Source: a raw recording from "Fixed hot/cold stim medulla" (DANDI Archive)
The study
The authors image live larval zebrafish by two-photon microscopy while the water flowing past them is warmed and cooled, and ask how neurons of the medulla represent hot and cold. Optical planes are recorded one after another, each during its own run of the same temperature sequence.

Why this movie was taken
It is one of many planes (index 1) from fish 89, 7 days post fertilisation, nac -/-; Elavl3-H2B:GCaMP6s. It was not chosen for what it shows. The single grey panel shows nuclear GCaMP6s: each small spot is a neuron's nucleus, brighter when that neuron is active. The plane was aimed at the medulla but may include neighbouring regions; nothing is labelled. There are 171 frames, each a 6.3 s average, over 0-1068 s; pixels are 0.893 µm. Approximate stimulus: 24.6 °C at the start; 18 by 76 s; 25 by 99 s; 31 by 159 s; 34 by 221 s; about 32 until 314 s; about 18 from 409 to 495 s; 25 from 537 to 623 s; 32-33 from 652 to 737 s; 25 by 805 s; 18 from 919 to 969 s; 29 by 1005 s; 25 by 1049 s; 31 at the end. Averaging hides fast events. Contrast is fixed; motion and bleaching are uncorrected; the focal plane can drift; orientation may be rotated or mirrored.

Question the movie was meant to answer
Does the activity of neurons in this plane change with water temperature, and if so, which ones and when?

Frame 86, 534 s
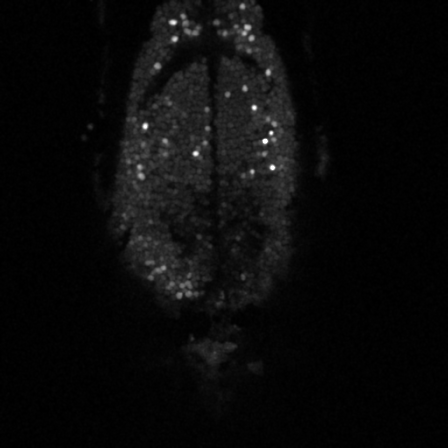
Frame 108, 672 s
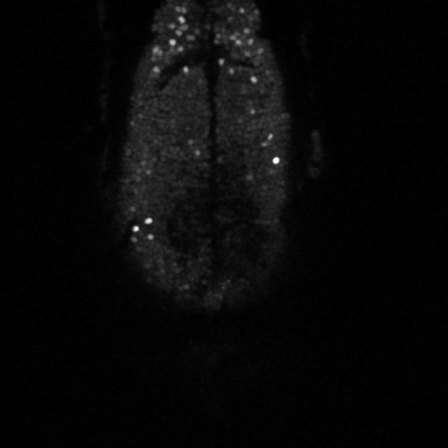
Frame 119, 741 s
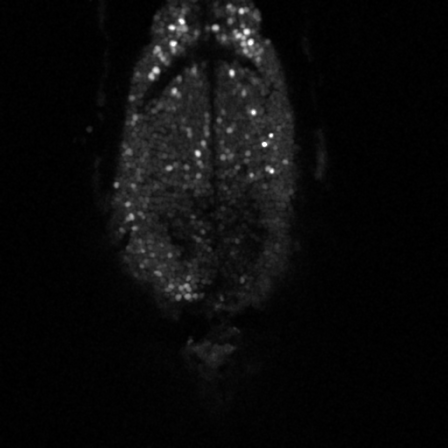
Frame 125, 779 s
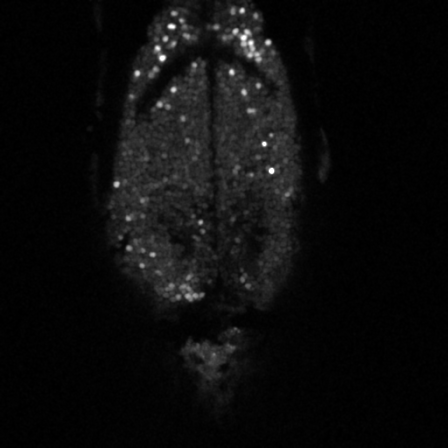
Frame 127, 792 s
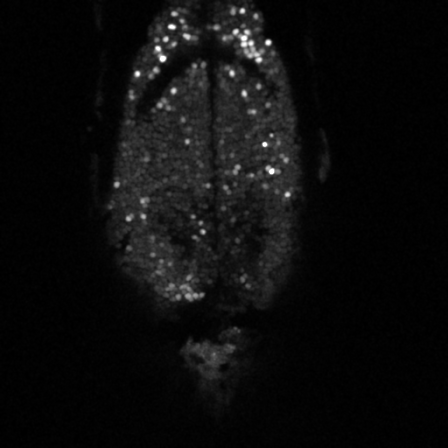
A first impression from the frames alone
Cold-responsive pair is silent at 25 °C after cold but active at 25 °C after heat. The pair is nearly gone at 534 s and dark at 635 s, after water has come up to about 25 °C from 18 °C. It is strong at 823-880 s, when water has come down to about 25 °C from 32-33 °C. It stays bright through tens of seconds of nearly constant temperature, so this is neither a simple temperature threshold nor a short rate response. It suggests hysteresis or coding relative to recent temperature (inference), which could tell a fish it is cooler than before. Alternatives are a lasting effect of the large 785 s surge, or small depth differences.

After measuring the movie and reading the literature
Cold neurons' activity depends on earlier water temperature
Two neighbouring cold-activated neurons in one zebrafish larva were bright in water near 25 °C reached by cooling from 32 °C but dim in similar water just reached by warming from 18 °C, and 16 of 18 usable cold cells in a second fish leaned the same way, though why is not settled.

What could not be shown comes first. The pair's steady 25 °C hold after cold is mostly out of focus, and a history model does not predict unseen stretches better than temperature plus rate. The path dependence is seen; its cause is untested.

Two adjacent nuclei beside the midline brighten whenever the water becomes cold. The first reader noticed that they look active near 25 °C after heat but not after cold. The plane moves strongly: between 540 and 590 s texture correlation with the post-heat section falls to 0.35-0.52, so darkness there says nothing about activity. At 635 s the water is already about 28 °C.

Frames with matched focus rescue a narrower claim, in both of 2 cells. At 527 s, warming through 23.5 °C, they are about 2x and 1x background. After heat, from 25.2 to 24.2 °C, they average 12x and 8x. Just after an earlier cold pulse, at 24.7 °C, they are 2.8x and 1.6x. At the flat 24.6 °C start they are 3.0x and 1.5x.

Image processing could not easily produce this: frames are single-plane 6.3 s averages under one fixed contrast, not projections. Averaging hides flicker and the display clips the brightest 18 °C values, but the contrasted values are essentially below the ceiling. The missing motion and focus correction could mimic it, which is why only texture-matched frames are used.

Slow indicator decay or delayed warming would act in the opposite direction. The 785 s surge had subsided before the pair rose again.

In other recordings, cold cells were chosen only from the cold and hot holds, then focus-matched. In fish 94, 16 of 18 were more active after heat (median 0.75 vs 0.00), although that hold was slightly warmer. Fish 89 plane 16 gave 22 of 28 but a small shift; plane 9 gave 9 of 16, not significant; plane 0 almost nothing in size; fish 62 has three cells. In all, 27 of 75 cells show a large effect, half from one fish, and 3 a large opposite one.

Partial adaptation fits best in-sample, in the pair and in 63 of 75 other cells, but on held-out blocks in only 29 of 75, and for the pair is no better than temperature plus rate (0.72 vs 0.76; 0.77 vs 0.75). With one fixed sequence the two cannot be separated well. Fish 94's two nearly flat holds argue for history; the pair's best frames, caught around warming, do not decide.

The nearest opened result is mouse lamina I cooling neurons, which accommodate to maintained cold and respond to any drop (PMC8374708). What is left as new is the equal-temperature contrast in zebrafish; the source paper could not be found and may contain it.

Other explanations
1. Absolute threshold plus instantaneous rate (warming suppresses, cooling excites). For: the best-focused after-cold pair frames are during or just after warming, the after-heat hold drifts down about 0.02 °C/s, and held-out fits are as good as the history model. Against: worse in-sample; 3x at the flat 24.6 °C start versus 12.7x at the same temperature after heat; fish 94's nearly flat after-cold hold is silent. Not excluded: about 0.3.

2. Focal drift. Accounts for the blackest frames (540-590 s) but not 527 s or 106 s, where texture matches as well as in frames where the pair is bright. As sole cause about 0.07.

3. Small temperature differences across a steep threshold near 25 °C (after-heat 24.6 vs after-cold 25.2 °C in fish 89). Contributes in fish 89; against it as sole cause: frame 85 dim at 23.5 °C, frame 18 dim at 24.7 °C, reversed offset in fish 94. About 0.07.

4. Thermal lag or slow indicator decay. Wrong direction, fitted lag goes to zero. A sensor reading behind the fish could delay things the right way but not for a 60 s hold. About 0.03.

5. Carry-over of the 785 s surge. Pair fell to 88/58 and 72/46 at 791-797 s, then rose at 804 s; the 364 s crossing gave the same rise. About 0.05.

6. Arousal, spontaneous flicker or order effect. About 0.08; needs randomised repeats.

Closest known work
Nearest opened: PMC8374708, mouse lamina I projection neurons imaged in vivo. Same: cooling-responsive cells, threshold mostly 22-27 °C, that decline in stable cold and respond to a temperature drop from different baselines. Differs: mouse spinal cord, faster ramps and 5 s holds, peak set by end temperature and said to be invariant to baseline. Left as new: an equal-temperature comparison after heat versus after cold, over about a minute, in zebrafish hindbrain-region cells.

PMC12151342 (opened), larval zebrafish: swim initiation depends on absolute temperature and its change; behaviour and models, no such test in the passages read.

PMC13171105 (opened): cold-selective mouse spinal projection neurons; no thermal-history test in the passages read.

PMC4851551 (opened; words searched absent): Drosophila cool cells, related only in being cooling-activated.

PMC4669073 (not available): heat perception timescales in larval zebrafish, known only from its citation.

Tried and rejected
- Contrast without focus control in the main movie: 22/35 cold cells in the claimed direction, p=0.22, 7 opposite by >0.3; none pass focus matching in the after-cold hold.
- Plane 9 without focus control looked strong (90/112, p=6e-11) but with it is 9/16, p=0.13: not used as support.
- Hot cells as a mirror: no consistent effect; 7/8 in the main movie higher after heat but focus-confounded.
- Model fits to cells picked for the effect are circular; replaced by all focus-valid cells.
- Held-out advantage for the history model: not found.
- Graded order in every movie: not found.
- Pure rate and lagged-temperature models: rejected.
- 635 s as a 25 °C example: rejected.

